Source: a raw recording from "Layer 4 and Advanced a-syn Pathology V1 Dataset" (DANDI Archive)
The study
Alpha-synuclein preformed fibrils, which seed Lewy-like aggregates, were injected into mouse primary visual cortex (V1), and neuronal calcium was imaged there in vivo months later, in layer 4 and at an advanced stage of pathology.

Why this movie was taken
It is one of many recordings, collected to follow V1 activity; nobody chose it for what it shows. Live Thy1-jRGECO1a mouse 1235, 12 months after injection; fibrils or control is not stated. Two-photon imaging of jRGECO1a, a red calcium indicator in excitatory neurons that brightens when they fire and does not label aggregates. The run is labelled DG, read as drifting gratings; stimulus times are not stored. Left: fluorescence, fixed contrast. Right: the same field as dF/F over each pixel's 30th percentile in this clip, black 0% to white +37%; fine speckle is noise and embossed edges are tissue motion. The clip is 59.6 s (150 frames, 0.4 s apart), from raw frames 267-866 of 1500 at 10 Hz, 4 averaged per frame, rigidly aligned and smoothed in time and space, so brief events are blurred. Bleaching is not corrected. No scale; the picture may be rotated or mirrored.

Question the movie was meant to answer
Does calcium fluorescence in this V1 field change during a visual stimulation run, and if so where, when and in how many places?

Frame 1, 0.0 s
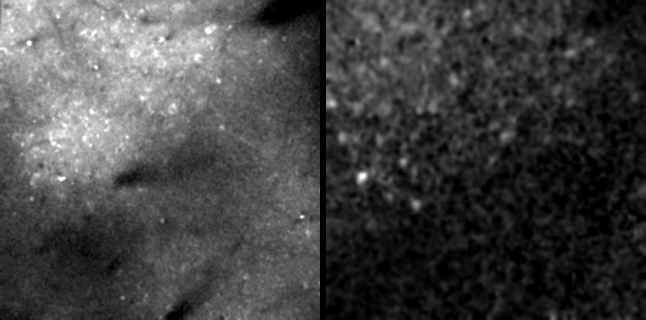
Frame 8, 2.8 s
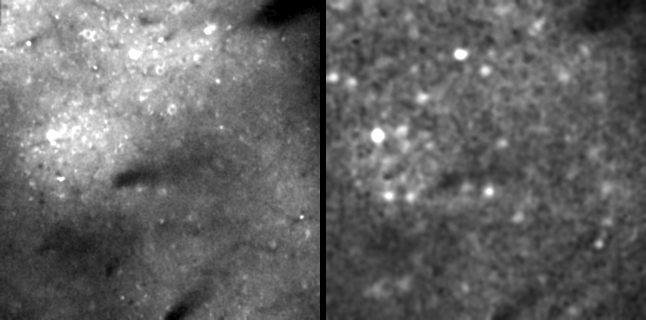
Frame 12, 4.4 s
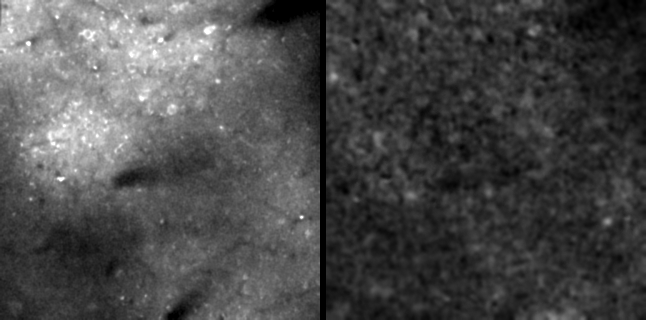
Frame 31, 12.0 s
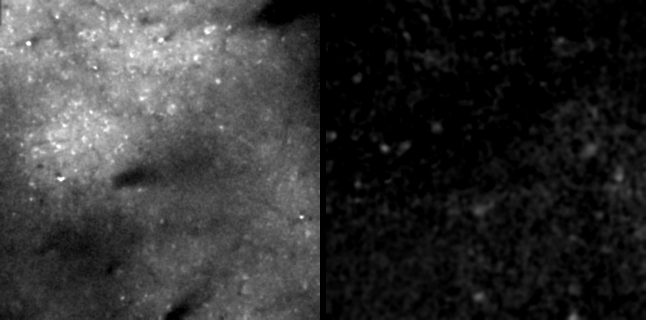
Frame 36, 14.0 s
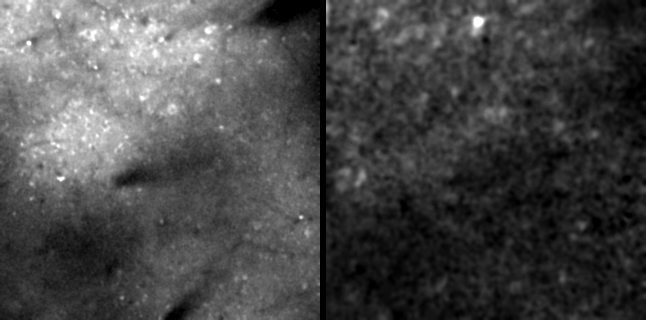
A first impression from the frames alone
The same two-cell pattern returns 32 s apart, and one member also fires near 15 s. At 0.0 s and again at 32.0 s the same margin site and the same second site stand out while most of the field is near baseline. The margin site also fires at 14.4-15.2 s. This is a concrete single-site example of the 16 and 32 s recurrence in the notes. It fits a tuned cell meeting the same grating again, with the opposite direction about half a sequence later. The eight-direction, 4 s sequence is a guess because stimulus times are missing. Chance re-firing of very active cells is the main alternative.

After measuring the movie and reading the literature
Two visual-cortex spots flash again 32 seconds later
Two small spots in one mouse's visual cortex brighten together twice, about 32 seconds apart, which fits (but does not prove) a repeating series of eight 4-second moving-stripe stimuli, while the suggested link to the opposite stripe direction at 16 seconds is not supported.

Some neurons in visual cortex respond to one direction of moving stripes. If directions are shown in a fixed order, such cells should fire again each time the order returns. The first reader saw two spots at the start of the clip and again 32 s later, and suggested this.

The decisive check, aligning to stimulus times or folding the whole recording, could not be run: the times are not stored and only 60 s was available.

The spots are real. Site A rises 45%, 45% and 30% above its surround at 0.4, 14.8 and 32.0 s, with a weaker event at 6 s. Site B rises 28%, 20% and 19% at 0.0, 16.8 and 32.0 s. The rises survive regression of image shift and field brightness. The first reader missed B's 16.8 s event. That the spots are cells is inferred. Random placement of as many events gives a joint 32 s repeat with probability 0.0011, but the pair was picked by eye.

One pair proves little, so I asked whether the field repeats. The lag of greatest pattern similarity is 32.0 s in 3 of 4 grating movies, one from each of three mice, and in 0 of 2 spontaneous movies. A 4 s rhythm is in 4 of 4 grating and 0 of 2 spontaneous movies. Implanting repeats in 6 of 59 sites of this mouse's spontaneous movie was detected 19 times in 20. This supports a fixed cycle of eight 4 s epochs; eight directions is a guess.

The evidence is not uniform. Corrected for all lags tested, this clip gives p=0.11, 1226 0.040, 1232 0.066 and the second grating run of this mouse 0.85. An event-lag test did not favour 32 s here. About as many sites recur at 36 and 40 s as at 32 s (14, 15 and 17 of 101). Each spot's own best lag is near 42 s, neither fires at 46-50 s, and without A and B the opening frames match 25.2 s better. Chance or arousal could explain this pair.

The half-cycle claim fails: 0 of 4 grating movies show a 16 s pattern excess, A misses 16 s by more than 1 s on both sides, and A and B do not fire together there. One event-based test in mouse 1226 favoured 16 s.

Averaging and smoothing blur timing but cannot make a 32 s repeat; a 60 s excerpt can make chance look regular.

Repeated tuned grating responses are ordinary, shown for this indicator line in PMC6181368. No paper on this dataset was found. Injection status is unknown, so nothing is said about pathology. What remains is a likely stimulus period, useful to others reusing the data.

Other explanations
1. Chance re-firing of active sites, about 0.25 for this pair. For: one joint repeat, chosen by eye; 15 of 101 ROIs active at 31.2-33.2 s and 6 at 0-1.2 s, so about 0.9 shared by chance (inference) against 2 found, B's ROI being below that threshold. Against: 0.0011 for a pair fixed in advance (uncorrected for selection); the recurrence in other mice.
2. Arousal, running or eye movement, about 0.1 as the whole cause; not measurable. For: 31-33 s is a busier moment. Against: no 4 s or 32 s structure in 2 of 2 spontaneous runs.
3. Motion or focus, about 0.05. For: A's shape changes and it borders bright structure. Against: events survive shift regression, with shifts at most 0.45 px in those frames. Focus was not measured directly.
4. Monitor light in the detector: cannot give compact sites. It may add to the 4 s field rhythm; the rhythm grows with tissue brightness here (13 to 43 raw units), so a purely additive leak is unlikely.
5. Opposite-direction response at 16 s, about 0.15. For: B's timing; C (16,186) and D (85,171) fire about 15-16 s apart, found after looking; one event-based test in 1226 (z 4.5 at 16.0 s). Against: 0 of 4 movies in the pattern test.
Processing: clip start truncates the first event; 4-frame averaging and 1-2-1 smoothing blur timing to about 0.4-0.8 s and make neighbouring frames alike, but cannot create a 32 s repeat, and the same processing shows none in the spontaneous movies. The 30th-percentile baseline shapes the right panel only; my traces use the left panel. The 60 s excerpt holds under two cycles, so it could make chance repeats look regular.

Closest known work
PMC6181368 (opened by passages) is nearest: Thy1-jRGECO1a mice, V1, gratings in eight directions, subsets of tuned cells, single trials and 5-trial means. Same indicator line family, area and response type; differs in being anaesthetised, not a fibril study, and with known stimulus times. What is left as new is only the inferred 32 s cycle of this dataset.
PMC6448874 (opened by passages): V1, eight directions repeated five times, 3 s grating plus 5 s grey, random order. Same repeated responses; different timing.
PMC8643497 (opened by passages): PFF-seeded mice, two-photon calcium imaging of somatosensory cortex at nine months; more spontaneous and whisking activity and synchrony. No grating work in the passages read.
PMC7092962 (not opened, abstract opening): grating responsiveness by depth in mouse V1.

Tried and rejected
Event-lag histogram with events shuffled within ROIs: here 32 s reached only z 1.4 and 24.8 s was higher (3.4), so this test does not support 32 s in this clip; in the other 1235 grating run 32 s was z -0.7 and in 1226 0.4; in 1232 it was 7.2. Only 27 of 101 ROIs here had two or more events. In 1226 the same test favoured 16.0 s (z 4.5). In 1232 strong secondary lags at 12 and 20 s (0.12, 0.11) add to 32 and argue against 16 s as a general opposite-direction lag; this is inference. C, D and E had no good 32 s repeat (r 0.00, -0.03, 0.16). 1226's spontaneous movie gave only 8 ROIs, so its ROI tests are weak; its all-pixel test was p=0.97 at 32 s. The bright object near (60,211) had no event above 3 MAD.

